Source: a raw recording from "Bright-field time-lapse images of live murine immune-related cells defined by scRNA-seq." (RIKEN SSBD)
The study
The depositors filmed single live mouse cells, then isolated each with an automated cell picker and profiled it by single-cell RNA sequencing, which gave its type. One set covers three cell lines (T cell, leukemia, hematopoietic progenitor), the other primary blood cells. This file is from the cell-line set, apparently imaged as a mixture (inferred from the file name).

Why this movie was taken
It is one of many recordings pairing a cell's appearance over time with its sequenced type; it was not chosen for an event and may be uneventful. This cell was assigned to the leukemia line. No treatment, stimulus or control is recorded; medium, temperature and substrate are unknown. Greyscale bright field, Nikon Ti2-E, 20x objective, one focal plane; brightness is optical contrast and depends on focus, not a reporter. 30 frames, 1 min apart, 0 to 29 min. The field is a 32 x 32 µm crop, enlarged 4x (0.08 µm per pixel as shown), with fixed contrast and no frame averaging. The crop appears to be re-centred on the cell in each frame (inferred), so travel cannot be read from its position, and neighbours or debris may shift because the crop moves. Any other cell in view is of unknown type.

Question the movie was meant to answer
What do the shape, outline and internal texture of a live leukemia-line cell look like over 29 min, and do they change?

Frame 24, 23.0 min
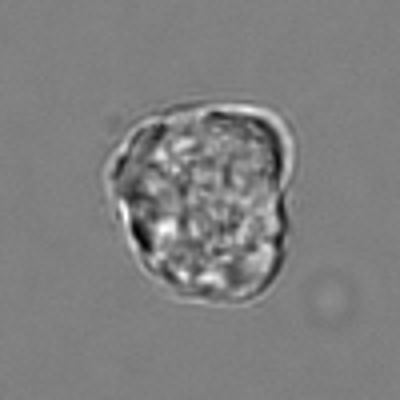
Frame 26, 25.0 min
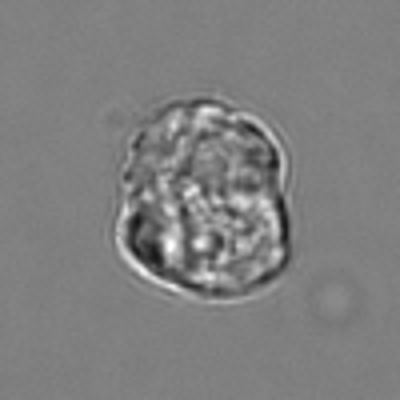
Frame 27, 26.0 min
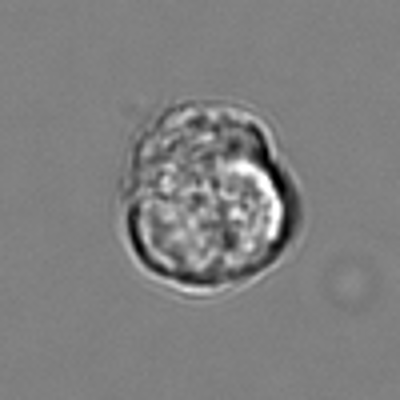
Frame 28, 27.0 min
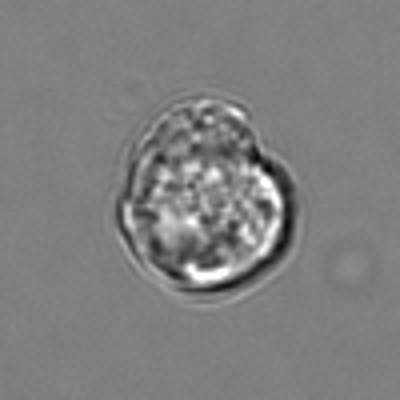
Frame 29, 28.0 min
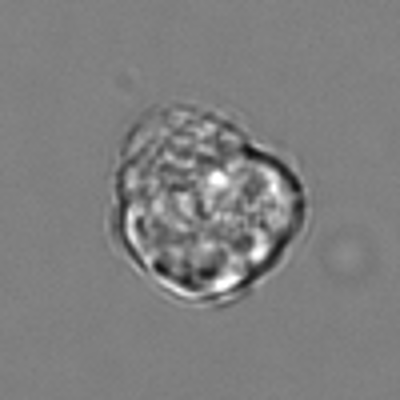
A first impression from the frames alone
The constriction stays nearly fixed relative to the dish while the cell moves through it. My notes left open whether this notch travelled along the cortex or was carried by rotation. By eye, against the out-of-focus particle and the debris, the notch keeps nearly the same position along the axis of movement from 23 to 28 min. It scatters by about 1 µm with no clear trend. From 24 to 28 min the cap end and base both advance by roughly 4 to 5 µm. In the cell's own frame the notch therefore passes from about 45% to about 20% of the length from the trailing end, and the cap then vanishes at 29 min. Classic descriptions of crawling lymphocytes report constriction rings that stay put relative to the surroundings while the cell body flows through. If that is what happens here, the late shape change is a brief bout of locomotion rather than random blebbing or an attempted division. The notch also moves inward, across the axis, by several µm, so it is not fixed in every direction, and only one side is deep.

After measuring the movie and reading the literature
A cell's side notch lags as it moves
In one movie of one mouse leukemia-line cell, a notch in the outline kept roughly its place along the direction of travel while the cell slid about 4 µm in three minutes, but it also cut about 4 µm sideways into the cell, so it was not truly fixed to the dish.

The claim that needs most care is "fixed relative to the dish". It rests on 1 notch in 1 cell, over three 1-min intervals, and was not repeated in 5 other movies. The tests that would establish a constriction ring (z-stack, cortical marker, marked substrate, frames every few seconds) cannot be run on these files.

What is seen: a rounded cell drifts slowly, then shifts 3.9 µm between 25 and 28 min. A notch on its right flank separates a shrinking trailing cap from the base. Along the travel axis the notch scatters with SD 0.8 µm and range 2.2 µm over 23-28 min while the centroid advances 4.2 µm, and it passes from 43-45% to 16% of the length from the trailing end. The first reader's figures along that axis are right. The reference is sound: particle fits are consistent and the masked background gives the same shift in 23 of 23 pairs.

What counts against a stationary ring: the notch moves 4.4 µm sideways, as far as the cell moves. From 23 to 25 min the cell does not advance. Automatic linking loses the notch at 26-27 min, where it jumps 2.7 µm. Seen from the cell it goes round the outline at a constant radius near 7 µm. The left flank has only a weak concavity, missing in some frames, and a shallow one remains on the right at 29 min.

The best reading, about even odds, is a brief shape-driven movement in which the cap is drawn into the base. That is inference; flow, contraction and grip are untested. Rotation is not dismissed: patch tracking hints at anticlockwise turning and whole-interior fits agree at 24-25 min and barely at 27-28 min, but the interval with the largest notch swing fits clockwise and another is at null. Two-body structure is the main rival: two rounded profiles collapse into one outline in the first minutes, and the base rim seems to continue under the cap.

Could the data handling produce it? Re-centred cropping would move the notch falsely, but it has been corrected. No frames were averaged. The single focal plane could make a cleft between overlapping or rolling lobes look like a constriction, and 1-min sampling could link different indentations. Neither is excluded.

The record does not mention it. The nearest opened paper describes rearward surface motion with forward extension in T cells in matrix; peristaltic amoeboid motion exists in theory. The classic constriction-ring papers were not retrieved. What remains new is a single ambiguous instance, of low interest.

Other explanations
1. Cleft between two stacked, merged or re-rounded bodies, about 0.25. For: two rounded profiles in frames 1-3 become one outline; area 244 to 186 µm2 and major axis 28.6 to 15.7 µm by frame 8; the base rim seems to run on under the cap in f27. Against: no second body separates again. Untested in z.

2. Rotation or rolling of a lobed cell, about 0.17. For: constant notch radius, 60° swing; patch tracking has the left side moving down more than the right in all three moving intervals, as anticlockwise turning would; whole-interior fits give 10-15° anticlockwise at f25-26 (r 0.51, above null) and 20° anticlockwise at f28-29 (r 0.34, barely above the null maximum of 0.32). Against: f27-28, the largest swing of the notch, fits best at 20° clockwise (r 0.40); f26-27 is at null (0.28); the weak left concavity does not turn with the right. Two of three earlier consecutive pairs were also at null, so the test is insensitive. Rolling out of plane is not excluded.

3. Chance coincidence of blebbing with displacement, about 0.08. Only one concavity could be linked for 4 frames in f8-30 and only in the dish frame, but the 2 µm cut-off makes that marginal.

4. Crop or registration artefact: effectively excluded for position.

5. Attempted division: unlikely; plate15_2 shows a true division, with two stable daughters, not matched here.

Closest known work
Nearest opened: PMC9090490 (passages read). Mouse cytotoxic T cells in 3D matrix cycle (about 100 s) between front-widening with uropod retraction and rearward surface motion with forward extension. Same: rearward surface shape coupled to advance. Differs: 3D matrix, polarised cells, fast 3D imaging, no dish-fixed notch in the passages read. Left as new: only one instance of a notch nearly stationary along one axis, in a leukemia-line cell in a dish.

PMC9614430 (passages): theory of peristaltic-wave amoeboid motion, with pinches on a contractile surface; theory only, tubular or channel-confined.

PMC11068741 (passages): bleb-based migration of monocytic cells in channels with rear contraction; confined, no stationary neck in the passages read.

PMC2808253 (passages): T-cell leukemia line moving by blebs after nocodazole; drug treated.

PMC9337749 and PMC4755752: opened, no match to the words searched. PMC4328143: abstract only, not opened. PMC7499394: not in the open collection.

Classic lymphocyte constriction-ring accounts are a recalled lead, not retrieved by checks.

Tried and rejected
Particle-only registration was checked against background texture and debris and holds. The first frame-30 particle fit failed (r 0.39) and was redone. Fine-scale curvature gave many false concavities, so 1 µm was used. Concavity linking was marginal and lost the notch at f27-28. Patch tracking hinted at anticlockwise rotation; whole-interior fits with a null were mixed: one interval clockwise, one barely above null anticlockwise, one at null, plus an anticlockwise fit at f25-26. Patch correlation was 0.74-0.93 in the static round cell, so that method works when texture persists. Background registration in other movies was too weak to use. Gain-boosted viewing saturated.

